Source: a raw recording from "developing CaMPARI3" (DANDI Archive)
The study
CaMPARI is a fluorescent calcium sensor that violet light converts permanently from green to red while calcium is high. Its fluorescence also dims reversibly on binding calcium, the opposite sign to GCaMP. To develop CaMPARI3, the authors expressed CaMPARI1 and candidate variants in mice with viral vectors and compared them by two-photon imaging of living visual cortex.

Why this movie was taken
It is one of many such recordings. Mouse phpV10-7 (P60) expressed CaMPARI1 variant 10 after retro-orbital injection of a PHP.N-capsid virus. Visual cortex, 100 µm deep by the recording's name, 950 nm, during visual stimulation of unstored type and timing. Left: fluorescence, fixed contrast. Right: same area, fall below each pixel's 85th percentile in this clip, in noise units (1 black, 10 white), so dimming looks white. The clip runs 0 to 59.6 s: 150 frames, 0.4 s apart, each averaging 12 raw frames. It is a 172 × 172 px crop of a 512 × 512 field, enlarged twofold and smoothed in time and space (more on the right); scale not recorded. Crop and excerpt were chosen using the authors' traces, so not at random. Motion and bleaching are uncorrected; tissue movement, stray light or vessel shadows may show, and faint flickering mottle on the right is noise.

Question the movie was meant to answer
Does this variant's fluorescence change during visual stimulation, and if so where, when and for how long?

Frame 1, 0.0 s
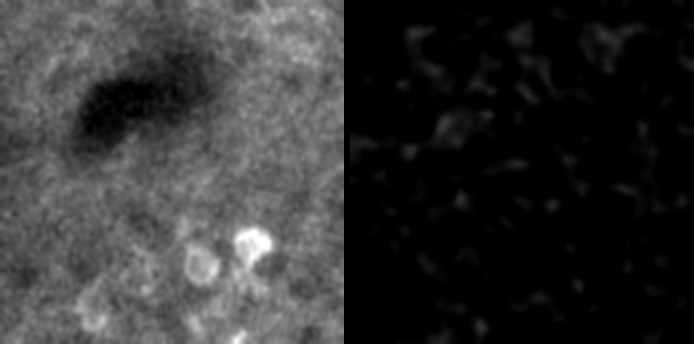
Neurons in superficial visual cortex, probably at the layer 1/2 border given the recording's 100 µm depth, are making the CaMPARI1 variant from a virus that reached the brain through the blood. A few cell bodies stand out from a diffuse neuropil of dendrites and axons too fine to resolve. One of them is a bright ring around a dimmer centre, as expected if the sensor fills the cytoplasm and is largely kept out of the nucleus. The large, elongated unlabelled gap is probably a blood vessel or its shadow, since blood carries no sensor and absorbs light.

When visual input makes a neuron fire, calcium enters through voltage-gated channels and, at synapses, NMDA receptors; pumps and exchangers then clear it. Calcium binding should dim this sensor reversibly, so activity would appear as a fall in fluorescence that recovers. Permanent conversion needs violet light, and none is mentioned here.

At the start, the tissue looks quiet: the cell bodies and most of the neuropil sit near their own bright levels, with only faint, scattered dimming that is mostly indistinguishable from noise. That fits low calcium, but one frame cannot show whether a stimulus is on or whether any cell will respond.

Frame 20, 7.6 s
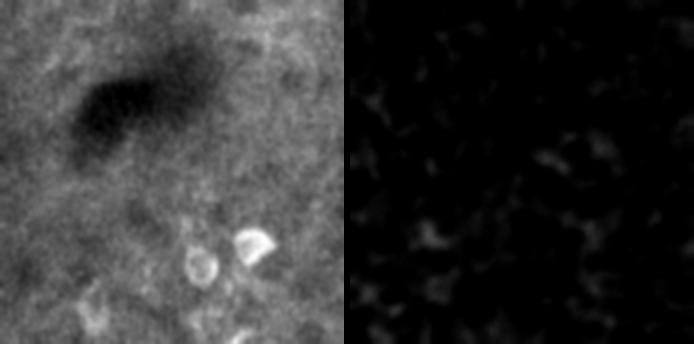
One small site in the neuropil, beyond the end of the vessel gap, dims and recovers within the first 2.5 s, while the labelled neurons stay quiet. The site sits on a rounded, sensor-poor patch. It is already slightly dim at the start, falls to about 7% below its surroundings at 1.2 s as a compact spot that becomes an arc, and is back by about 2.4 s. A brief burst of spikes in a weakly labelled soma could do this, with the arc as its thin cytoplasm around the nucleus. A slight change in depth, cutting more of a sensor-poor nucleus, could look the same.

The labelled cell bodies hold close to their upper brightness, and by 6.4 s they and the neuropil are brighter still, which fits a sensor largely free of calcium. The other weak spots change place from one moment to the next, so they look like noise.

This does not prove silence. Isolated spikes may let in too little calcium to dim this sensor above the noise, and any stimulus shown now may simply not drive these cells.

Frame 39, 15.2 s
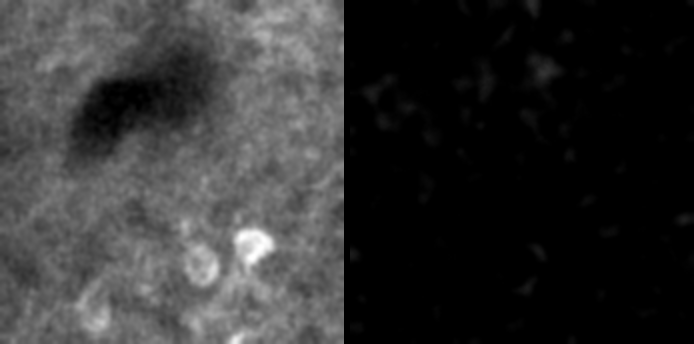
The labelled neurons dim slightly and briefly, but no cell gives a clear calcium response. Around 8.8 s the wedge-shaped neuron falls about 5% from its bright level, the ring-shaped and more distant ring-like neurons about 3%, and the neuropil under 2%. All recover by 11.2 s. In the neuropil this is thin, patchy dimming near the noise floor that changes place between frames, and a fainter version returns near 14 s before fading by 15.2 s.

Weak input shared by many cells could do this, with calcium entering dendrites and axons and a few spikes adding slightly more to the somata. But three neurons and the neuropil falling together is also what a brief loss of light or a small change in depth would produce, and is at least as likely. Nearby vessels can cause this without calcium: in mouse visual cortex expressing only GFP, apparent fluorescence also changes by about 1% as vessels change size (PMC12119086). A stimulus-driven response would be more convincing if one cell stood well clear of the rest and stayed dim over several frames.

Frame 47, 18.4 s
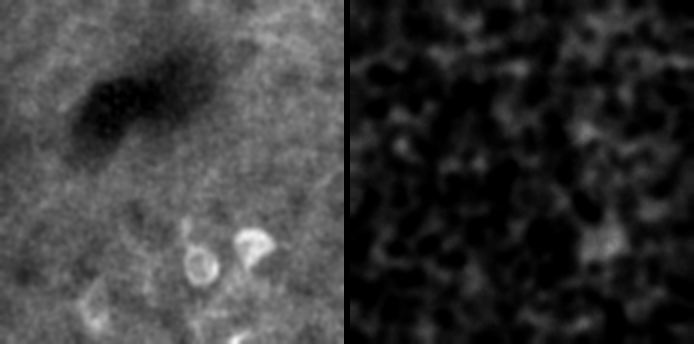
The wedge-shaped neuron now gives the first clear cell-specific dimming, a good candidate for calcium. After near-silence through 17.2 s, it starts to dim at 18.0 s and is about 7% down at 18.4 s. Its rim dims nearly as much as its interior, so the soma darkens as a whole. The neuropil also falls, but by under 3%, and the neighbouring ring-shaped neuron by only about 1%. Two spots in the neuropil, one beside this cell and one farther toward the vessel gap, strengthen too.

A plausible reading is that shared synaptic input is raising calcium in many dendrites and axons, while the wedge-shaped neuron fires enough to load its soma. Calcium entering through voltage-gated channels with each spike would dim sensor throughout the cytoplasm within a second. The difference between neighbouring cells argues against a simple loss of light.

The wedge cell keeps its outline and does not move sideways as it dims, so sideways movement is an unlikely cause. A small change in depth remains possible. Stimulus timing is unknown, and recovery is not yet seen.

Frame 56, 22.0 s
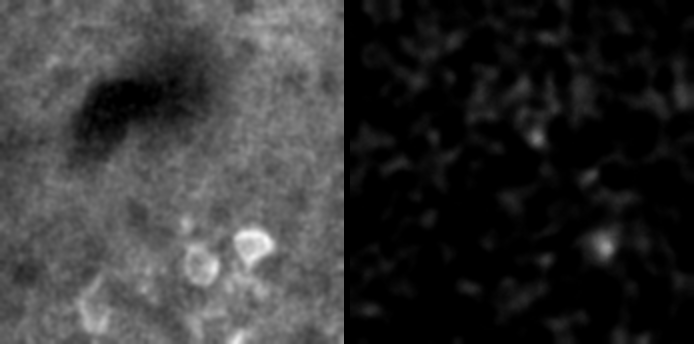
The wedge-shaped neuron remains dimmed while its surroundings recover, so the response narrows to one cell. It stays 7 to 8% below its bright level from 18.8 to about 21.2 s and is still 5 to 6% down at 22.0 s. The neuropil is back to within about 2%, and its two spots do not last, which weakens my earlier suggestion of sustained shared input. A small new spot near the vessel gap at 21.6–22.0 s is too brief to interpret.

Repeated firing could keep calcium in this soma raised for about 3 s, and slow release from the sensor could prolong the dimming: CaMPARI1, the parent sensor, unbinds calcium more slowly than its successor (PMC6202339).

The cytoplasm-rich rim dims by about 5 to 6% and the interior by 8 to 9%. Some of that difference comes from blur mixing the cell's edge with quieter neighbours. Dimming of the rim is expected for calcium and would not follow from the nucleus alone coming into view. The cell keeps its place and outline, and the ring-shaped neuron stays within about 2.5% of its bright level. A small depth shift is therefore less likely than calcium, though not excluded.

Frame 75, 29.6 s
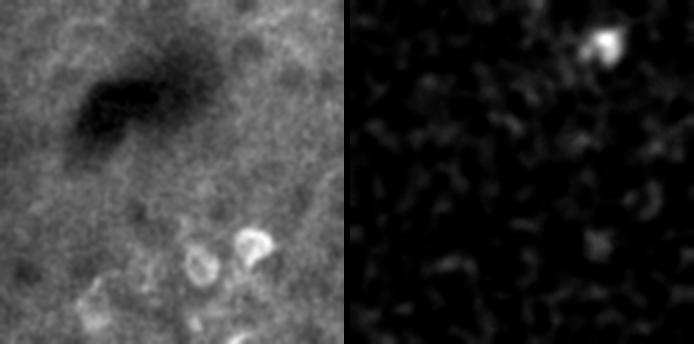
The site beyond the vessel gap that dimmed at the start now gives the strongest local dimming so far. First, the wedge-shaped neuron recovers gradually: it is about 3% down at 23.2 s and back at its bright level by 25.6 s, as expected when pumps and exchangers clear calcium and the sensor lets it go. At 23.2 s the site itself dims briefly, as an arc about 6% below its surroundings.

Its main fall begins near 28.0 s, and by 29.6 s it is about 12% below its own bright level and 10% below its surroundings. A rounded, sensor-poor patch has been there throughout and now becomes darker. The compact, notched shape suggests a weakly labelled soma whose cytoplasm dims around its nucleus, probably as a burst of spikes opens voltage-gated calcium channels. Most neuropil and the ring-shaped neuron fall by only 1 to 2%, which argues against a general loss of light.

The repeated return to one place suits a recurrently active cell. It also suits a sensor-poor soma whose slice deepens slightly each time, since a dark patch was already there. The wedge-shaped neuron dims by about 4%, too little to interpret. Recovery at the site is not yet seen.

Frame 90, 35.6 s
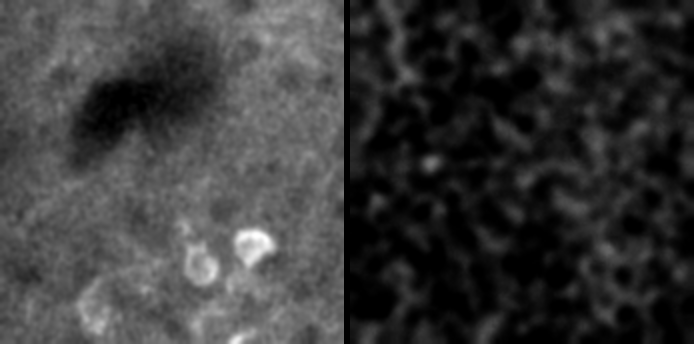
The responding site beyond the vessel gap returns to baseline: it is weaker at 30.4 s and close to its surroundings by 31.6 s, so the whole episode lasts about 3.5 s, with its half-strength portion nearer 2.5 s. That suits a short burst of spikes in one cell, after which pumps and exchangers clear calcium and the sensor lets it go. It is also briefer than the wedge-shaped neuron's dimming, as expected if that cell fired for longer.

The rounded dark patch remains at the site after recovery, at the depth it had before, so it is probably a standing sensor-poor soma or nucleus. Calcium in its thin cytoplasm could have deepened it, but so could a brief change in depth. The labelled neurons show no clear change of outline or sideways movement as the site recovers, so nothing independent points to a shift.

The neurons and neuropil are then almost silent through 34.4 s. At 35.6 s the neuropil dims by about 3% across most of the field and the wedge-shaped neuron by nearly 5%. Shared weak input or a small loss of light could each explain it, and the tiny spot beside the vessel gap is too new to interpret.

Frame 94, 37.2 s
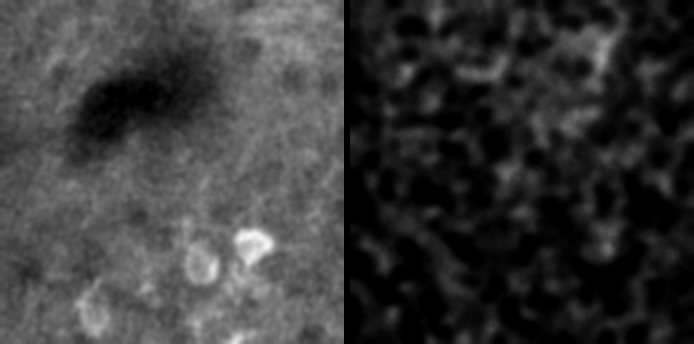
The site beyond the vessel gap dims again, to about 8 to 9% below its surroundings at 36.4–36.8 s, slightly less than at 29.6 s. A compact spot appears at 36.0 s and fades into a thin streak by 37.2 s. A brief burst of spikes in a weakly labelled neuron could do this, with calcium entering and clearing within about a second.

This is at least its fourth dip at one place, after those near 1, 23 and 30 s, which suits an intermittently active cell. As the site dims, however, its rounded dark patch becomes more distinct, so a small depth shift bringing a sensor-poor nucleus further into view remains an alternative. Ending as a streak suits a displaced edge better than a filling soma.

The wedge-shaped neuron falls 5 to 6%, about half of it shared with the neuropil, which is nearly 3% down. That is well short of its own fall at 18–21 s once the surroundings are allowed for. The ring-shaped neuron falls by about the same amount as the neuropil by 37.2 s, which suits a field-wide change. The tiny spot beside the vessel gap is gone by 36.4 s.

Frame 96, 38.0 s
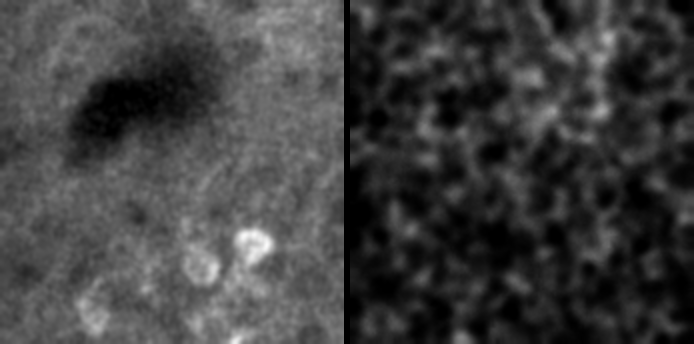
The whole field dims together, without a clear response in any one neuron. By 38.0 s the neuropil is about 4% below its bright level, the ring-shaped neuron 4 to 5%, the wedge-shaped neuron 6%, and even the sensor-poor vessel gap 4 to 5%. The fall is somewhat greater around and beyond the vessel gap than near the labelled cell bodies.

Shared synaptic input could raise calcium in many dendrites and axons at once. But a similar fractional fall in neuropil, a soma and the vessel gap is more simply a loss of light. Vessel dilation is one possible cause, since blood absorbs both excitation and emitted light: in mouse visual cortex expressing only GFP, fluorescence changes track the area of nearby vessels (PMC12119086).

The wedge-shaped neuron falls only about 2% more than the neuropil, less than half its excess at 18–21 s, so firing is not clearly shown. At the site beyond the vessel gap, the streak thins into a broken line rather than filling a soma, which favours a shifted edge over a burst of spikes.

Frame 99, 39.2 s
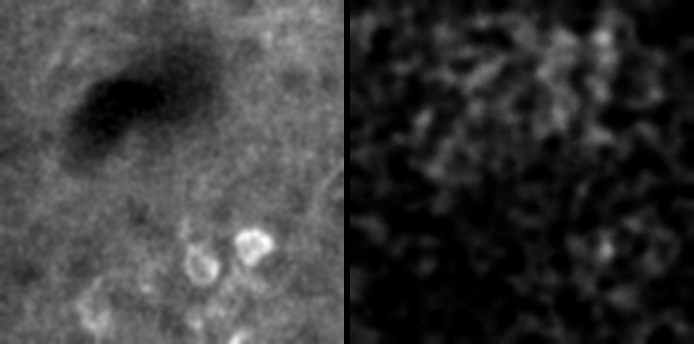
The neuropil around the labelled cell bodies returns part-way towards baseline, while dimming persists around the vessel gap and beyond its end. It is still widespread at 38.4 s, but by 39.2 s the tissue near the cell bodies is quieter. Calcium clearing from dendrites and axons could produce this retreat if input persisted only near the vessel.

The streak beyond the gap has now held roughly its place for about 2 s, and the dark-patch site at its end stays about 6% below its surroundings, so it is more than flicker. A second band lies along that end of the gap. Dimming that lingers beside a vessel suits a larger blood shadow from vessel dilation, though no diameter change is clear here. Local input is the alternative.

The wedge-shaped neuron is still nearly 7% down at 38.8 s and about 5% at 39.2 s, roughly 3% more than the neuropil. That is a real but modest excess, and it follows the field-wide change, so it does not indicate a burst of firing.

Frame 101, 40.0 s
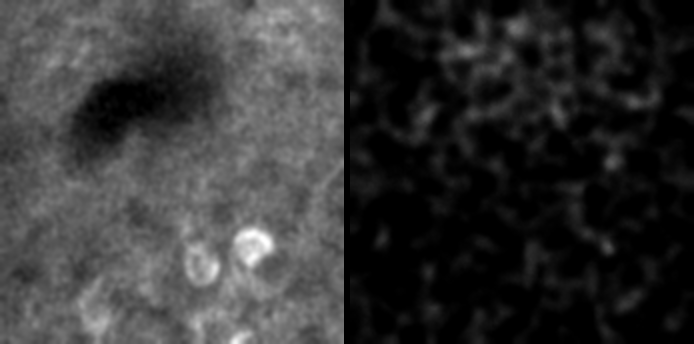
The neuropil around the vessel gap is returning toward baseline, ending the field-wide dimming that was strongest about 2 s earlier. The fade is gradual: the neuropil is less than 2% down by 40.0 s, and the streak and band beyond the gap's end weaken at 39.6 s and break into faint, scattered patches. Pumps and exchangers clearing calcium from many dendrites and axons could produce this decline. So could returning light as a nearby vessel narrows, which would also explain why the tissue beside the gap recovers last.

The wedge-shaped neuron recovers over the same period, from about 7% down at 38.8 s to 3% at 40.0 s. Its outline looks slightly rounder, but the change is within the frame-to-frame noise and the cell has not moved sideways. Its dimming has risen and fallen with the neuropil throughout this episode, as expected for a shared cause or shared input, so this is poor evidence for a separate burst of firing.

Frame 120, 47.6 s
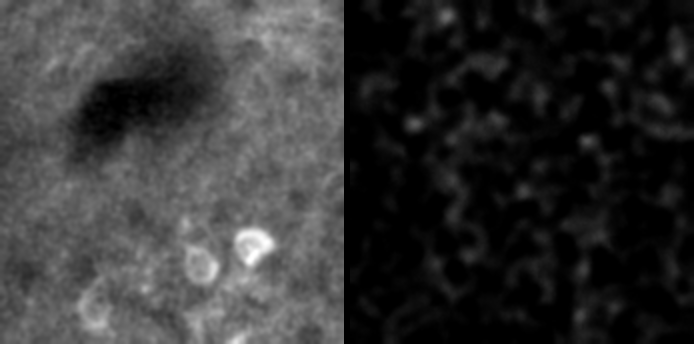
The neurons give no clear calcium response over these 7.6 s. The neuropil finishes recovering first: by 41.2–42.4 s almost all dimming is gone, so the sensor in most dendrites and axons is back near its brightest, low-calcium state. Such a full return this late shows that bleaching has cost little so far. Weak dimming of 1 to 2% then returns across the neuropil and stays patchy through 47.6 s, without building or outlining a soma.

The most compact patch, in the neuropil between the vessel gap and the wedge-shaped neuron, is strongest at 45.2–45.6 s and fades by 46.4 s. A smaller spot lies close by at 47.6 s, but slightly displaced. A brief local calcium rise in a few processes is possible, though the patch is too weak and short-lived to separate from noise.

The wedge-shaped neuron recovers with the neuropil by 41.2 s and thereafter stays within about 2.5% of its bright level, barely more than its surroundings, so there is no sign of renewed firing.

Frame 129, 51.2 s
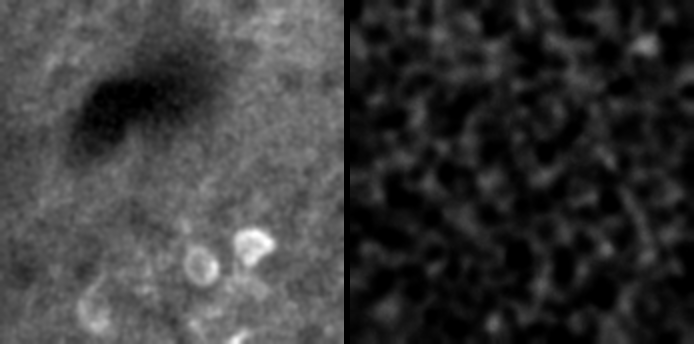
The neurons still give no clear calcium response. Instead, weak dimming spreads across the neuropil, which is about 3% down and most evenly dimmed at 51.2 s. The ring-shaped neuron falls by the same amount, and the wedge-shaped neuron reaches nearly 5% at 50.4 s, where a faint spot shows over it, before easing back to about 4%. Shared weak synaptic input could load many dendrites and axons slightly, but a small loss of collected light would lower the neuropil and the somata together in just this way. Gradual bleaching could also contribute this late in the clip, though only dimming that never recovers would support it.

Two local features are more structured. A curved band in the neuropil well away from the vessel gap changes shape between 47.6 and 50.0 s and is lost by 50.4 s. Calcium filling one process would be expected to keep to that process, so an arc that reshapes suits noise or a shifting edge better. At 51.2 s a compact spot and a thin streak, possibly a neurite, are too new to interpret.

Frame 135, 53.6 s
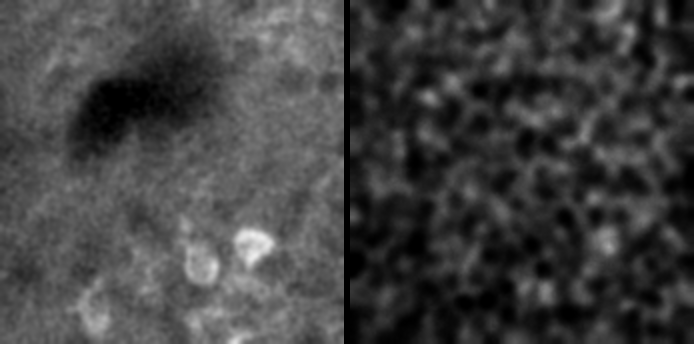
The whole field dims again, and the wedge-shaped neuron dims more than the rest. The dimming at 51.2 s first retreats around the labelled cell bodies by 52.4 s, then returns from 53.2 s. At 53.6 s the neuropil and the ring-shaped neuron are both about 4% below their bright levels. Partial recovery argues against steady bleaching as the whole cause, and equal falls in neuropil and a soma suit a shared loss of light, though shared weak input remains possible.

A small spot over the wedge-shaped neuron has held its place since 52.0 s. By 53.6 s this soma has fallen about 7%, as much in total as at 18–21 s, but now more than half is shared with the neuropil. The 3% that belongs to the cell alone could be a few spikes raising somatic calcium, and is about half its excess in the earlier event.

The compact spot and streak seen at 51.2 s are gone by 52.0 s. A patch at the vessel gap's edge and a bent band nearby appear at 52.4–53.2 s, then break up, too briefly to assign to a neurite.

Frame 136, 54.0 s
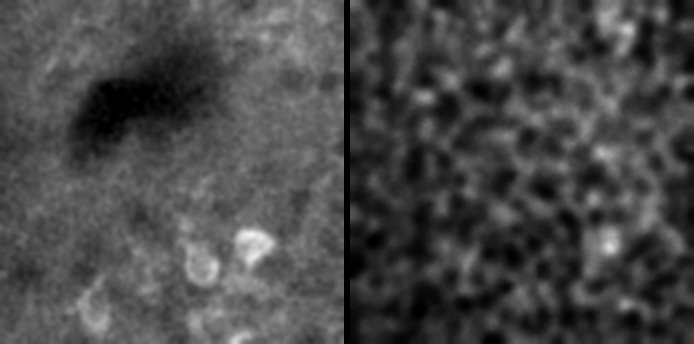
The wedge-shaped neuron dims further than its surroundings, making a modest calcium rise in this soma somewhat more plausible. At 54.0 s it is about 9% below its bright level, a deeper fall than at 18–21 s, but the neuropil and the ring-shaped neuron are both down about 5%. The excess that belongs to this cell is therefore nearly 4%, growing slowly since 53.6 s. A few spikes adding calcium faster than pumps and exchangers remove it could produce this build-up.

The dimming covers the whole soma, rim included, and the cell keeps its outline and position, as expected if calcium were rising throughout its cytoplasm. A loss of light explains the part shared with the ring-shaped neuron, but not this excess, unless bright, sharply focused structures lose more than diffuse ones when the depth shifts slightly.

The neuropil dims most on the wedge cell's side, up to and beyond the vessel gap, with a few compact patches. Shared weak input or a vessel's changing shadow could contribute, but the patches are near the noise and need to persist.

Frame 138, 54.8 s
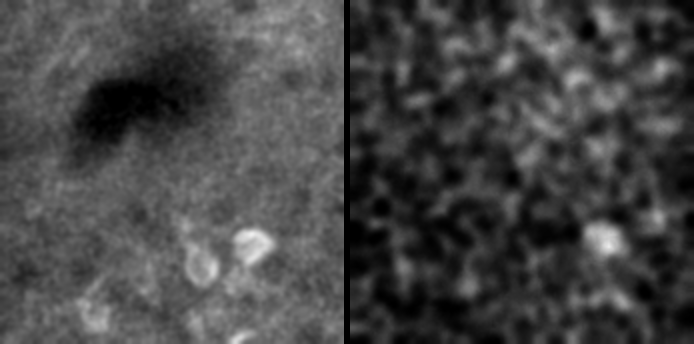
The wedge-shaped neuron reaches its deepest dimming, the second candidate calcium response after that at 18–21 s. It is about 10% below its bright level at 54.4–54.8 s, and its patch covers most of the soma. Renewed firing could do this: each spike opens voltage-gated channels, and calcium builds up in the soma faster than pumps and exchangers remove it. A gradual rise since 52.0 s suits accumulating spikes better than one abrupt burst.

About half of the fall is not its own. The ring-shaped neuron and the neuropil are both down about 5%, as is the vessel gap, so a general loss of light or a shadow from a wider vessel probably lies underneath. The remaining 5% is close to the cell-specific part of the earlier event.

The rim dims by nearly 9% and the interior by about 10%, so the whole soma darkens rather than just its nucleus. That fits calcium in the cytoplasm, though this cell has also dimmed more than the neuropil in earlier field-wide episodes, so some of the excess may be a stronger response to the same optical change.

Weak, shifting dimming persists in the neuropil toward and beyond the vessel gap.

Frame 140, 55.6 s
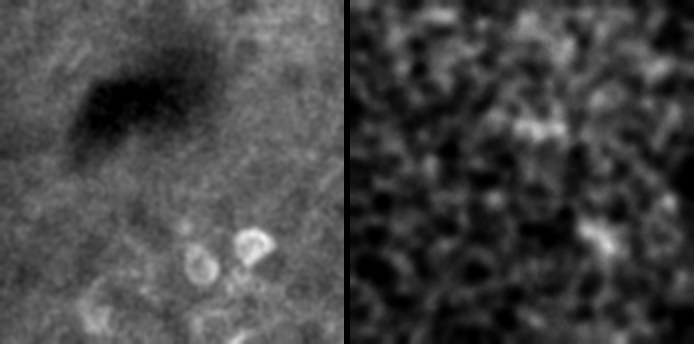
The wedge-shaped neuron stays dimmed but is past its peak. It is still 9 to 10% down at 55.2 s and about 9% at 55.6 s, while the neuropil and the ring-shaped neuron hold at 4 to 5%. If calcium caused the excess, the cell has held it raised for over a second since the clear rise at 54.4 s, and clearance may now be starting to outpace entry.

By 55.6 s the strongest part of the dimming has narrowed into an oblique band across the soma. Calcium diffuses through a soma quickly, so the cytoplasm should recover fairly evenly, and the cell's rim and interior do in fact rise together. The band is therefore probably what stands above the noise in a soma recovering as a whole. A slight depth shift could add to it, but the outline and position of the cell do not change.

A bar of dimming builds along the vessel gap's border, on the side facing the labelled cells, and is strongest at 55.6 s. A widening vessel or shadow explains it at least as well as local dendritic or axonal calcium.

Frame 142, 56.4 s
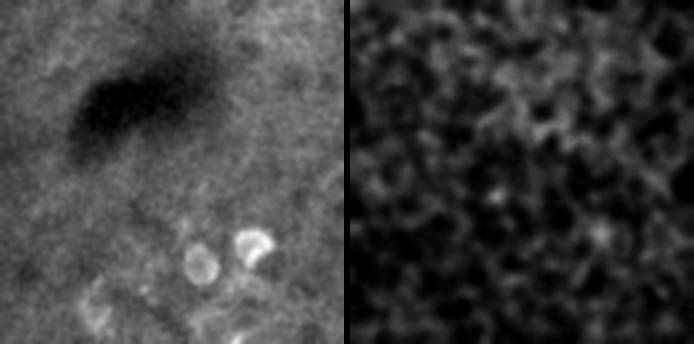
The wedge-shaped neuron is recovering from its second candidate calcium response. It rises from about 9% down at 55.6 s to 7% at 56.0 s and 5 to 6% at 56.4 s, as its oblique band shrinks to a faint spot. The neuropil and the ring-shaped neuron change little at first and are still about 4% down at 56.4 s, so the soma's own excess, roughly 4% at 55.6 s, has dropped below 2%. Recovery of this cell ahead of its surroundings suits calcium clearance: pumps and exchangers remove calcium once firing stops, and the sensor then releases it. The strong phase lasted about 2 s, shorter than the episode at 18–22 s.

A single change in light does not explain that lead, although it can explain the slower, shared component. The bar along the vessel gap's border is also fading by 56.4 s, so input ending or a vessel narrowing again could link it with the neuropil.

A small spot in the neuropil between the vessel gap and the labelled cells keeps its place throughout, but is too weak to assign to a neurite.

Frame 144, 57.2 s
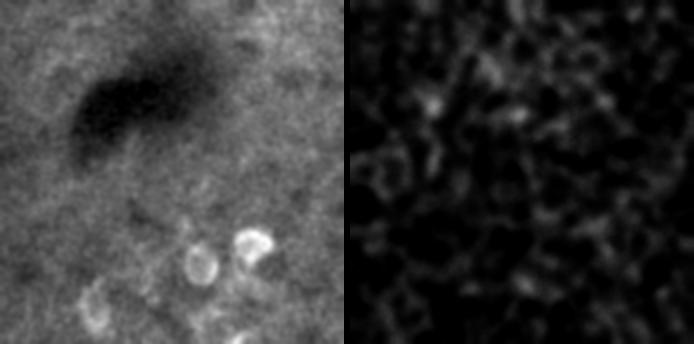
The wedge-shaped neuron nearly completes its recovery: its faint spot of dimming is weaker at 56.8 s and gone by 57.2 s, when the soma is still about 4% below its bright level but little more than 1% below the trend of the neuropil. Calcium clearance would bring the sensor back toward its bright, calcium-free state this way, within about 2.5 s of the peak.

The neuropil and ring-shaped neuron also brighten over the same 0.8 s, to between 2 and 3% down, most visibly around the labelled cells. This slower, joint recovery suits a shared cause, either input ending across many processes or collected light returning to normal. The small spot between the vessel gap and these cells also fades, leaving no evidence of a lasting neurite response.

The few compact spots that remain lie mostly along or within the vessel gap's border, where little sensor is present, so a changing shadow or noise explains them better than calcium.

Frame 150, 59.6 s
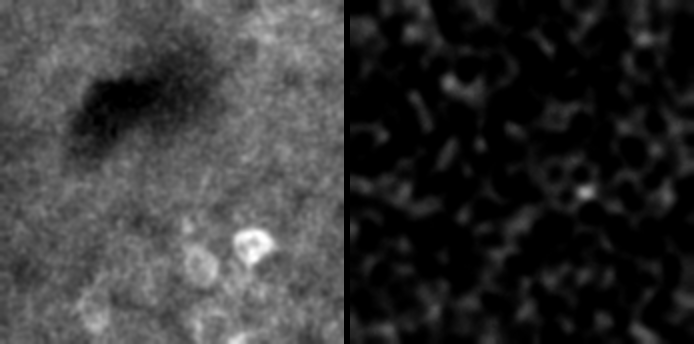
The neurons end the clip near, but not quite at, their bright, low-calcium state. The neuropil stops recovering at about 2% below its bright level from 58 s onward, and the wedge- and ring-shaped neurons settle about 2 to 3% down, with no renewed response. The near-complete return argues against bleaching as a major cause of the dimming I noted at 51.2 s. The small remainder could be slow bleaching, a slow change in light or focus, or weak residual activity.

The site beyond the vessel gap dips once more, by about 4% relative to its surroundings, near 58.4–58.8 s. A compact spot also builds in the neuropil between the wedge cell and the vessel gap, faint at 58.8 s and strongest at 59.6 s. Calcium entering a small dendritic segment could do this, but the last frames are noisier and the clip ends before any recovery.

Overall, the wedge-shaped neuron at 18–22 s gives the best candidate response, because its neighbours barely dim. Its second, at 54–56 s, is deeper but half shared with the field. Both reverse within seconds without a measurable change in the cell's outline. Without stimulus times neither can be called visually driven.

